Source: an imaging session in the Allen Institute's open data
# A steady run is not a steady state: visual cortex hands the same scene from one set of neurons to another

A mouse runs at about 52 cm/s, and stripes stream past at a rate set by its own feet. For half a minute its average pace holds and, apart from a few split-second interruptions, so does the scene. Average activity in its visual cortex slips by only a tenth. Underneath that average, however, one small group of neurons fades and another takes over, and a pause of two or three seconds sends both back toward the start.

This handover could be seen because this particular mouse alternated between long, fast runs and minutes of stillness. The same habit exposed a second regime. When the animal sat still, a brief rotation of the picture left two visual areas subdued for about two seconds, and often pulsing together at 3.5 Hz. In both cases, what the neurons did depended heavily on the preceding seconds.

## The circuit and the experiment

Primary visual cortex (V1) receives the retina's signals through the thalamus and exchanges dense connections with its neighbour, the lateromedial area (LM). Both also receive signals about movement and arousal. One influential proposal is that they use these to predict the visual consequences of running, and respond when the prediction fails.

The mouse was a 101-day-old male in the first session of an Allen Institute OpenScope series on prediction. Its excitatory and inhibitory neurons made the calcium indicator jGCaMP8s, tethered to ribosomes so that it concentrates in cell bodies. The two classes cannot be told apart here. A two-photon microscope followed 1,789 neurons, 855 in V1 and 934 in LM, about 11 times a second for 72 minutes. Each area was sampled at one site, near 54, 190, 290 and 400 µm below the surface, roughly from the border of layer 1 to layer 4 or upper layer 5. Activity is given as percent change in fluorescence (ΔF/F).

For 26 minutes the running disc drove a pattern of vertical stripes. On 140 occasions the stripes halted, vanished or rotated by 45° or 90° for 0.35 s. The rotated stripes drifted at 2 cycles per second whatever the mouse was doing. Other periods offered briefly flashed gratings, prerecorded stripe motion that ignored the disc (called replay here), a noise film and small patches for mapping receptive fields. The mouse ran for 48% of the session, and its pupil was then about twice as large in area as at rest.

The neurons were strongly visual. Their stimulus-specific responses began about a tenth of a second after onset, 73% distinguished among grating directions, and 82% responded repeatably to the film. All measurements below come from this one mouse.

## Early cells give way to late cells

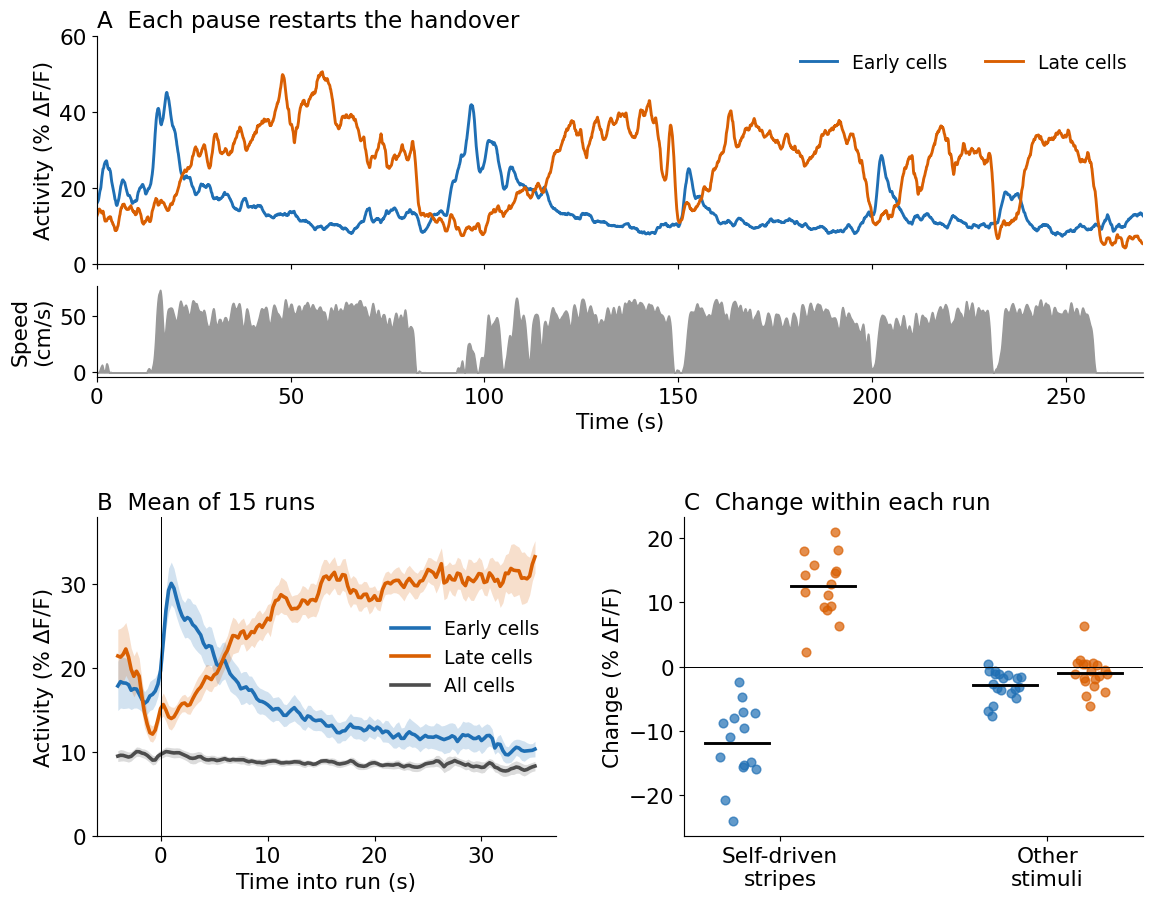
The mouse made 15 runs of more than 20 s while driving the stripes. Between the opening seconds of a run (1–7 s) and its later part (15–45 s), 125 neurons reliably lost more than five percentage points of ΔF/F and 62 gained as much. Call them early and late cells. Together they made up a tenth of the population, and both kinds occurred in V1 and in LM.

Early cells fell from 24% to 12% ΔF/F while late cells climbed from 19% to 31%. Both trends held in all 15 runs, even when each run played no part in choosing the cells. The two groups crossed about six seconds in. Each changed with a time constant near 7 s, although the rise was less well pinned down (4–18 s) than the fall (5–10 s). The average over all neurons slipped only from 9.3% to 8.4%.

The process was quickly undone. After each of ten pauses lasting 1.6–3.4 s, the late cells resumed at a lower level, on average 17% against 35% before, and the early cells regained strength. A 0.35 s rotation or disappearance of the stripes knocked the late cells down too, but they were largely back within three or four seconds. Disruptions came about every 12 s during the runs, and the handover was just as large with them left out.

Behaviour explains little of this. Speed wavered between about 40 and 60 cm/s but averaged 52 both early and late, and pupil area grew by about 4%. Time into the run accounted for about half the variation in each group's activity, whereas speed, pupil and gaze together accounted for 15%. The surrounding tissue showed almost none of the change. Nor were the cells simply timing the exercise. In 19 long runs in front of other stimuli, late cells did not rise (−1 point) and early cells fell by only 3 points.

The handover was most evident near 290 µm, where 24% of neurons took part, against 7.5% near 190 µm. Signal size differs between depths, but a nearly twofold difference remained when reliability alone counted.

The likely mechanism is adaptation working in two directions. Heintz and colleagues (2022) found that a sustained stimulus depresses some V1 pyramidal cells and sensitizes others, according to the balance of input from parvalbumin and somatostatin interneurons. A plausible guess here is that the early cells recruit inhibition onto the late cells, which escape as the early cells tire. The handover did not look like a switch to neurons preferring the opposite direction of motion, since both groups contained cells preferring each direction. As a group, though, late cells barely responded to the brief, slow vertical gratings used to test this (under 1%, against 5–6% for early cells).

Whether it matters that the mouse caused the motion is unknown. Its own stripes passed at about 7 cycles per second, and the replayed ones at only 2–3, so any fast, sustained motion might do the same.

## Cells excited by a halt mostly prefer stationary stripes

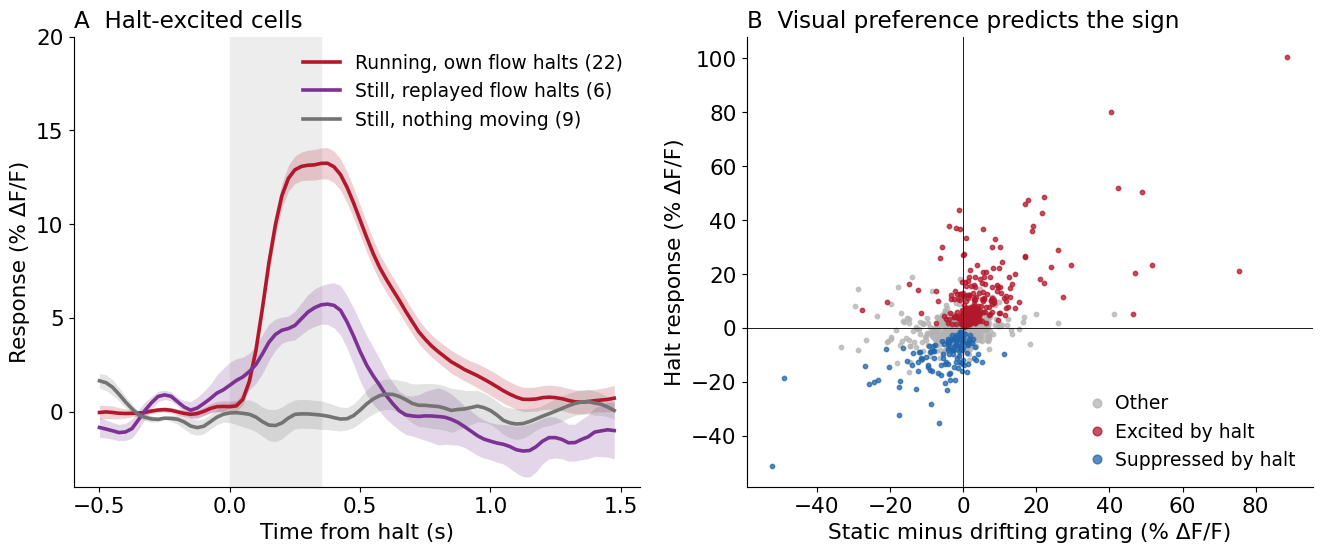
When the stripes froze during a run, 265 neurons (15%) were excited and 136 (8%) were suppressed. The excited cells reached half their peak in 0.15 s and averaged 10.4% ΔF/F. Nine halts that fell while the mouse was still, and so changed nothing on the screen, moved no neuron detectably.

Such responses have been read as prediction errors (Keller and colleagues, 2012). Much of the response here needed no failed prediction. In the separate flashed-grating trials, 79% of halt-excited cells preferred stationary to drifting stripes, against 49% of unaffected cells and about a fifth of halt-suppressed cells. Across all neurons, this preference correlated with the halt response at 0.56, or 0.38 by rank, which discounts the few very large responses. The halt-excited cells also responded when replayed motion stopped in front of a stationary mouse (4.4%, six trials), and when the mouse stopped the stripes itself by ceasing to run (5.3%, 17 stops).

The other disruptions recruited different but overlapping sets of neurons. Vanishing stripes excited 17% of cells, a 45° rotation 13% and a 90° rotation 24%. About 60% of halt-excited cells answered at least one of these, but only 1–2% of all neurons were excited by all four events, so few qualified as general detectors of surprise. Neurons responsive to the rotated gratings actually gave larger responses when replay was interrupted than when the mouse's own flow was. For the 90° rotation the figures were 23% and 17%, with the mouse running in both, although replay supplied only five such trials and the population as a whole showed no such advantage (1.4% and 1.7%).

This fits the proposal of Muzzu and Saleem (2021) that halt responses arise from a preference for slow motion, amplified by running. The roughly twofold advantage of running halts over stationary ones is about the size of the running gain described below, although the stationary mouse also saw slower stripes. One observation points the other way. Two replayed halts caught the mouse running, and they gave only 5.4%, half the response to a halt of its own flow. Vasilevskaya and colleagues (2023) argued from such a difference for a true error signal. Two trials at a slower stripe speed cannot settle the matter.

## At rest, a brief change leaves a lull and often a rhythm

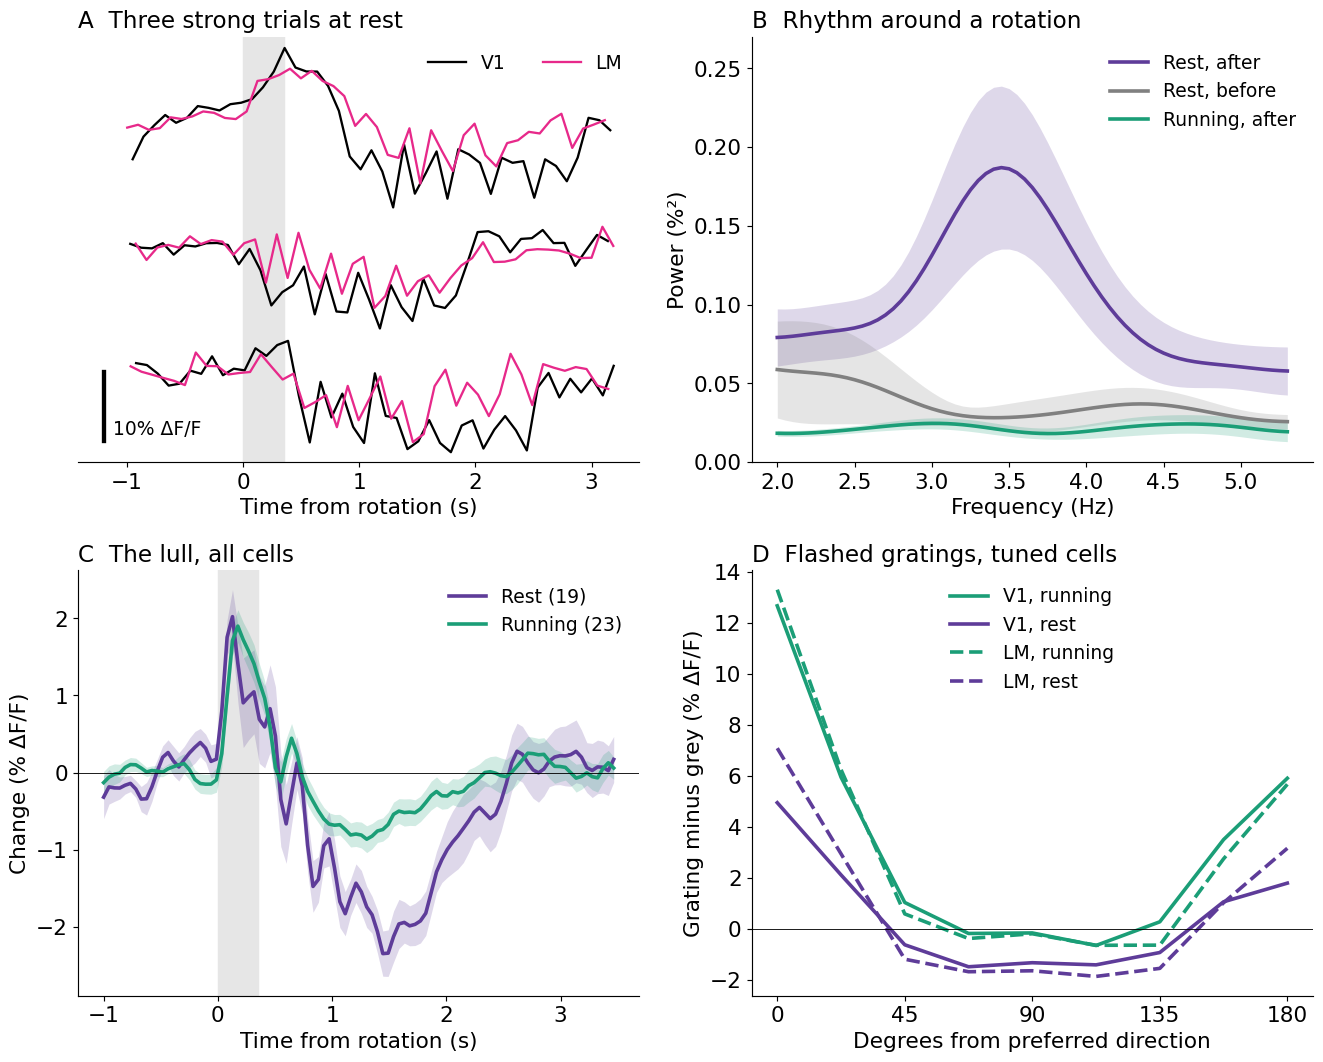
A rotation of the stripes initially raised the population's activity by about 2% ΔF/F whether the mouse ran or sat. What followed was different. In the resting mouse, neurons often began to rise and fall together at about 3.5 Hz, and this continued well after the original picture had returned. Near 290 µm, power between 3 and 5 Hz grew 3.7-fold on average. It rose in 14 of 19 trials and stood clear of ordinary resting fluctuations in about half. During running it did not change appreciably (1.1-fold, 23 trials).

V1 and LM shared the beat, with a coherence of 0.83 on a scale where 1 means perfect locking. The other five populations below 180 µm all peaked within a tenth of a cycle of the V1 cells at 290 µm. Of those V1 cells, 98% swung in the same direction as the population above them. The surrounding mesh of axons and dendrites pulsed too, but about 80% of cells still agreed with its signal fully removed. Movement of the brain would be expected to brighten some cells and dim others, and the disc was still throughout.

The rhythm rode on a lull. Between 0.8 and 1.8 s after the rotation began, activity lay below its previous level in 18 of 19 trials, and firing inferred from the calcium signal was down by a quarter. In that interval about 215 neurons were suppressed and 55 excited. The trough came at about 1.5 s and recovery at about 2.5 s. The running mouse showed a dip in fluorescence about a third as deep, with no loss of inferred firing. The lull was not fatigue in the cells that had just fired: the most strongly driven neurons stayed at or above baseline while others sank.

Visually evoked 3–5 Hz oscillations are known to reduce the responsiveness of mouse V1 neurons (Einstein and colleagues, 2017), and they have been tied to the loop between thalamus and cortex (Nestvogel and McCormick, 2022). The probable explanation is that an abrupt input tips the resting loop into alternating bursts and silences. The thalamus was not recorded, so this is an inference.

Not every change was enough. Vanishing stripes produced a lull at rest without a clear rhythm. Rotations during replay, when the resting mouse was already watching motion, produced only a shallow dip and no clear gain in rhythm, but the moving stripes had already doubled the power in this band. For a still animal facing a still picture, a rotation was also a sudden onset of motion, and that may have been the trigger.

## At rest, gratings redistribute activity; running makes them add to it

In the running mouse, flashed gratings raised mean activity by 1.6% ΔF/F over the grey screen left by an occasional skipped flash. They excited about 700 neurons and suppressed 190. In the resting mouse they added nothing overall (−0.3%, indistinguishable from zero), exciting about 150 neurons and again suppressing 190. The resting counts rest on somewhat fewer trials, but the change in balance is large.

Resting neurons still saw the gratings (panel D above). A tuned cell responded to its preferred direction by 6.0% on average, but orientations far from its preference pushed it 1.5% below its grey-screen level. Because any one grating is wrong for most cells, many small losses cancelled a few large gains. Running raised the preferred response to 13% and shrank the suppression to 0.4%.

Amplification by running is well known (Niell and Stryker, 2010). Here it was uneven. Near 190 µm, running multiplied preferred responses by 3.5 in V1 but by only 1.7 in LM. The areas were alike near 290 µm (2.5 and 2.3), near 400 µm (1.6 and 1.8) and among the few cells near 54 µm (about 1.4 in both). Of the populations sampled, V1 at 190 µm, in layer 2/3, was therefore the most dependent on the animal's state. Moderate pupil dilation at rest did not reproduce the effect: responses were 6.2% with a small pupil and 5.9% with a larger one.

A likely account is that resting cortex has more background activity for a stimulus to inhibit, while running lowers that background and strengthens the visual drive. The steep dependence in layer 2/3 of V1 might reflect local disinhibition, which this recording cannot identify.

## A few neurons respond best when the eye is shut

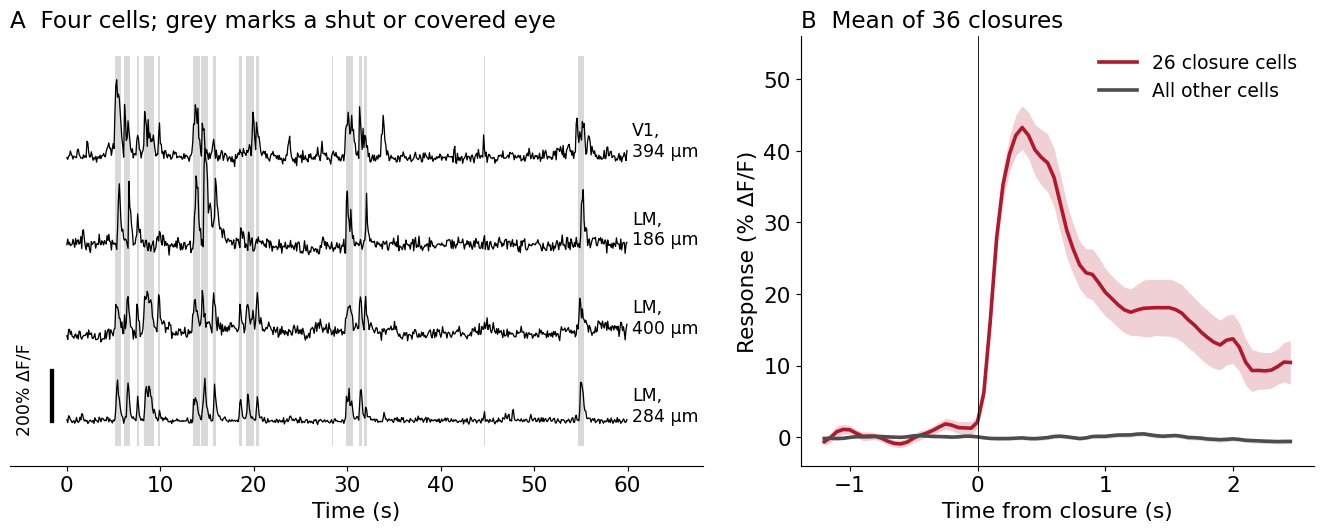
On 36 well-separated occasions the filmed eye was shut or covered for more than 0.3 s, typically for 0.7 s. These episodes came in clusters while the mouse fidgeted on the spot, which suggests grooming. The population average barely moved, but 26 neurons (1.5%) responded strongly, by more than 15% ΔF/F. They averaged 36%, and cells picked from half of the closures gave 31–37% in the other half.

For 24 of the 26, eye closure was a better stimulus than any drifting grating. Their median response was 27%, against 5% to their best grating. They occurred at all four depths and in both areas, about three quarters of them in LM.

Their neighbours within 25 µm did not respond, which argues against a shift of the tissue or stray light. Fidgeting with the eye open barely moved them (about 2%). They followed the closure instead of anticipating it, reaching half their peak after 0.15 s, the same delay as the visual response to a halt. About half were also excited when the stripes vanished with the eye open, five of them more strongly than by closure.

The simplest guess is that these cells signal a sudden darkening of the whole visual field or, for some, a sudden loss of pattern. Touch from the lid or a paw is another possibility. Either way, a neuron that seems nearly unresponsive to drifting gratings can be vigorously driven by something the animal does to its own eye.

## Large events are rare and unevenly shared

The median neuron produced about 2 large calcium transients a minute, counting those at least five times its noise level. A typical one reached 43% ΔF/F and lasted 0.37 s at half height. These probably reflect bursts, with many single spikes going unseen. Rates ran from under 0.06 a minute in the quietest tenth of cells to over 7 in the busiest tenth, which supplied a third of all such events. Much of that spread may be optical. Brighter cells yielded more events at every depth, and 87% of the quietest tenth lay in the dim shallowest and deepest populations. At the two middle depths the range was about fourteenfold, from 0.6 to 8 a minute.

A single grating lifted about 7% of neurons clearly above their grey-screen fluctuations during running, and 3.5% at rest, where chance would give 1–2%. The most responsive tenth of cells carried 65% of the excitation evoked by a given direction during running and 73% at rest. Running thus widened participation while leaving the code sparse, as expected if extra drive lifts additional cells over their firing threshold.

## Preferences hold while the details drift

Flashed gratings came before and after the long exposure to stripes, about 32 minutes apart. Of 1,062 neurons tuned during running at the start, 78% kept their preferred orientation to within 22.5°, where chance would give 38%. Among cells clearly tuned on both occasions, the median shift was about 8°.

The full pattern of responses across directions was less fixed. Equal-sized samples of running trials correlated at 0.63 within one period but at 0.45 across the gap. The loss was greatest in V1 at 190 and 290 µm, and small in both areas at 400 µm. Average gaze was unchanged. The focal plane drifted by 3–11 µm over the session, however, so not all of the change need be neural.

Twenty-six minutes of vertical stripes left no detectable lasting fatigue. A few minutes afterwards, neurons preferring vertical responded about 30% more strongly than before. Most groups preferring other orientations gained too, perhaps because the mouse was now running faster with a wider pupil. A reasonable reading is that stable wiring fixes what each neuron prefers, while adaptation and state set how strongly it responds. In this mouse, those faster influences could halve or double a neuron's activity within seconds, with no change in the scene before it.

